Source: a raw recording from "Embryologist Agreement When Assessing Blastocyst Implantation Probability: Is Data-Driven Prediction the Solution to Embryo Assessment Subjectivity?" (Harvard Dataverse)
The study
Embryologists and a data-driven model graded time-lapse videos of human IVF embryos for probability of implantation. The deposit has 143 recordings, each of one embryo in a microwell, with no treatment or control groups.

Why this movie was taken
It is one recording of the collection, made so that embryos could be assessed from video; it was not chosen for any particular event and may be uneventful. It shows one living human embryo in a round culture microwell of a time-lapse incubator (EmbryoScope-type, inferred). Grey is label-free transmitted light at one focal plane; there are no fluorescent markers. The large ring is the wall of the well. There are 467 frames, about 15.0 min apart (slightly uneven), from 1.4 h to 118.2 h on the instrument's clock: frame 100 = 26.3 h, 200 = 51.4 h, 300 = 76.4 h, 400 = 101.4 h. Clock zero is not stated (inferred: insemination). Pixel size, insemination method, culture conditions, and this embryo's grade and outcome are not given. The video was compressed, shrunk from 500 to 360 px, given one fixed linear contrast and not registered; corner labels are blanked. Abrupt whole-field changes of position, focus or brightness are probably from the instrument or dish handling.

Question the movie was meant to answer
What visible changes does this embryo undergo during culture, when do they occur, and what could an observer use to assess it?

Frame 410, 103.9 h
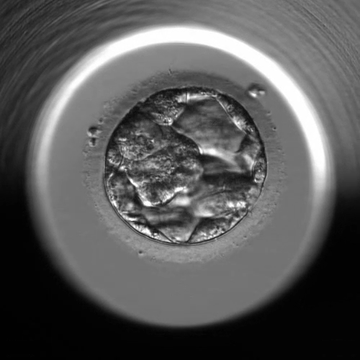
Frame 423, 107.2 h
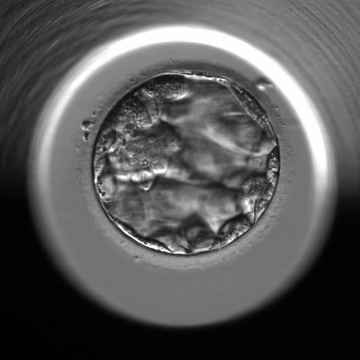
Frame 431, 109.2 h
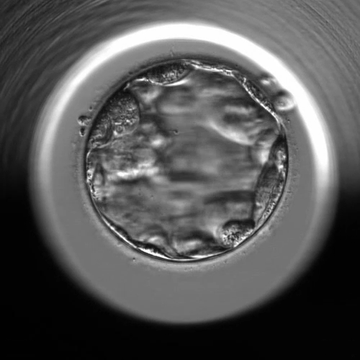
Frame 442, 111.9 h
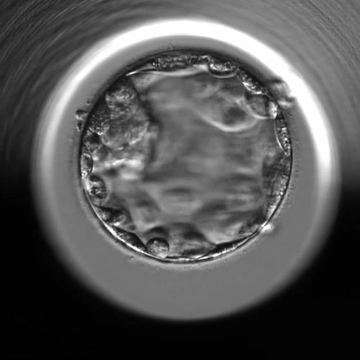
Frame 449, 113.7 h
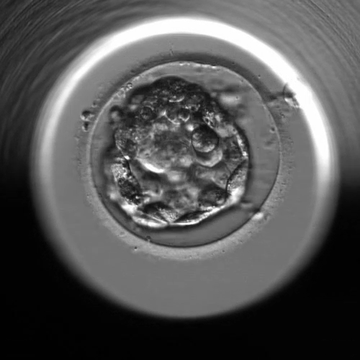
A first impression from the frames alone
Each of the three contractions follows rounding of a trophectoderm cell. Seen: a wall cell rounds at the right from about 100 h before the 101.4 h contraction, one rounds at the lower right by 109.2 h before the 109.7 h dip, and one rounds at the upper right by 112.7 h before the 113.2 h collapse. The last is preceded by about 4% narrowing, like a small leak before the main failure. Known: in mouse blastocysts, mitotic rounding can weaken junctions and trigger cavity leakage. Inference: the same coupling may act here. Against it, other wall cells bulged near 106.2-106.7 h and 111.4 h without an immediate collapse, so the match could be chance in a proliferating epithelium.

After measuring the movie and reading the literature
Do rounded wall cells precede embryo shrinkage?
A human embryo shrank three times with a rounded body visible in its outer wall beforehand, but only one of these was clearly a dividing cell, and rounded cells were so common that the match may be chance.

The tests that would establish a link, blind scoring against quiet hours in many embryos, a DNA label and a leak dye, were not done. The one count possible, unblinded and in one embryo, speaks against a specific link.

A blastocyst is a ball of cells whose outer wall pumps fluid into a cavity. It grows until the wall leaks, then shrinks and refills. The first reader proposed that each of three shrinkages followed rounding of a wall cell, as if a dividing cell loosened its junctions.

The shrinkages are real: by two methods radius falls 5-9% at frames 398-400, 4-5% at 432-433, and about 4% at 445-446 before a major collapse. The embryo retreats from an unmoved zona, so processing or focus did not make it.

A rounded body precedes 3 of 3, but a division is seen in only 1 of 3. At lower right a flat cell rounds at 431-432, furrows at 433 in the frame of the dip, is two-lobed at 434 and flattens. Before the first contraction a rounded cell is visible from about 393 to 405 and never visibly divides. Before the large collapse the body is small, bright and of unknown identity.

Rounded bodies are common: 16 of 16 frames from 431 to 446 contain one, and others at 410-412 and 417-421 sit in uninterrupted growth. By eye about four in five hourly windows would contain one, so the match is weak evidence. A cell beside the inner cell mass with a plate-like bar at 441 was followed by no fall. In TEJW_213 one minor dip accompanies a rounded cell, yet rounded cells sit in its wall for about three hours without a clear contraction. The other two embryos were hatching and could not test it. No repeat is demonstrated in 3 of 3 other movies.

For the large collapse another site competes: beads outside the zona at upper right from 429, a wall notch at 443-444 and a vesicle outside at 447. The beads persisted over four hours without collapse, so this too is inference.

I favour coincidence in a proliferating wall (about 60%), with a division-linked leak at 433 as a rival (about 20%). The nearest opened paper, PMC6993166, attributes human contractions to weak tight junctions; another calls the mechanism unresolved. A mouse precedent is remembered but unopened. The record is silent and the source paper was not found. Only the same-frame furrow and dip in one embryo is left as possibly new; cause, order and leak site are untested.

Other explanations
(a) A dividing wall cell opens a transient leak, at least at 433: about 20%. For: furrow and dip in the same frame; regained size as daughters flatten. Against: 1 of 3 contractions; a probable division at 441 without a fall (it lies beside the inner cell mass, so is an imperfect control); leak site unseen. (b) The collapse at 446-449 starts where material crosses the zona at upper right: about 15%. For: beads from 429, notch at 443-444, vesicle outside at 447 on the detached side. Against: debris was nearby before 429; beads persist for over 4 h without collapse; 1 event; the beads may be passive. (c) Wall tension changes first and rounds the cells: about 4%. Against: rounding at 394-398 and 431-432 occurs while radius rises. (d) Handling, focus or processing artefact: under 1%; the embryo shrinks away from the zona in an unmoved well.

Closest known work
Nearest opened: PMC6993166 (passages), human blastocyst contractions by time-lapse, attributed to fluid leaving through weak tight junctions. Same event type; the passages do not link it to a dividing wall cell. What would be left as new is the same-frame furrow and dip in one human embryo, as a coincidence only. PMC6993169 (passages): collapse over 50% volume and pregnancy; discusses gap junctions. PMC11247853 and PMC10546075 (passages): collapse, aneuploidy and prognosis; the first calls the mechanism unresolved and suggests weak wall under rising pressure. PMC13571819 (passages): lumen review; junctions break when pressure-induced tension exceeds adhesion; cites Chan et al. 2019. PMC8096435 (passages): cites Chan for contractility and cavity size. Mitosis-linked collapse in mouse is, from memory, in Chan et al. 2019 (Nature); not found or opened, so a lead only. PMC4696517 and PMC7132200 (search openings only): rounding force in MDCK cells and E-cadherin loss in rounding Drosophila cells. PMC6912163 (opened): no match.

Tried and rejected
Automatic wall-bulge score: jumped when the traced boundary switched and did not isolate the known dividing cell at 431-434, so its silence counts for nothing. Circle fit: unreliable at 403-421, at 447-449 and in most TEJW frames. TEJW radius step at 430-432: boundary switch, not counted. Hatching embryos as tests: too many rounded cells and an open zona. 'Small leak before the main failure': the narrowing of about 4% at 446 is real, but at 15-min sampling it may be the start of the same collapse. Artefact check: shrinking to 360 px, compression and fixed contrast cannot create an outline retreating from the zona; the single focal plane can hide or reveal rounded cells as they move through focus, and so does limit the rounding count. The unwrapped strips stretch tangentially, so shapes were checked in raw crops.

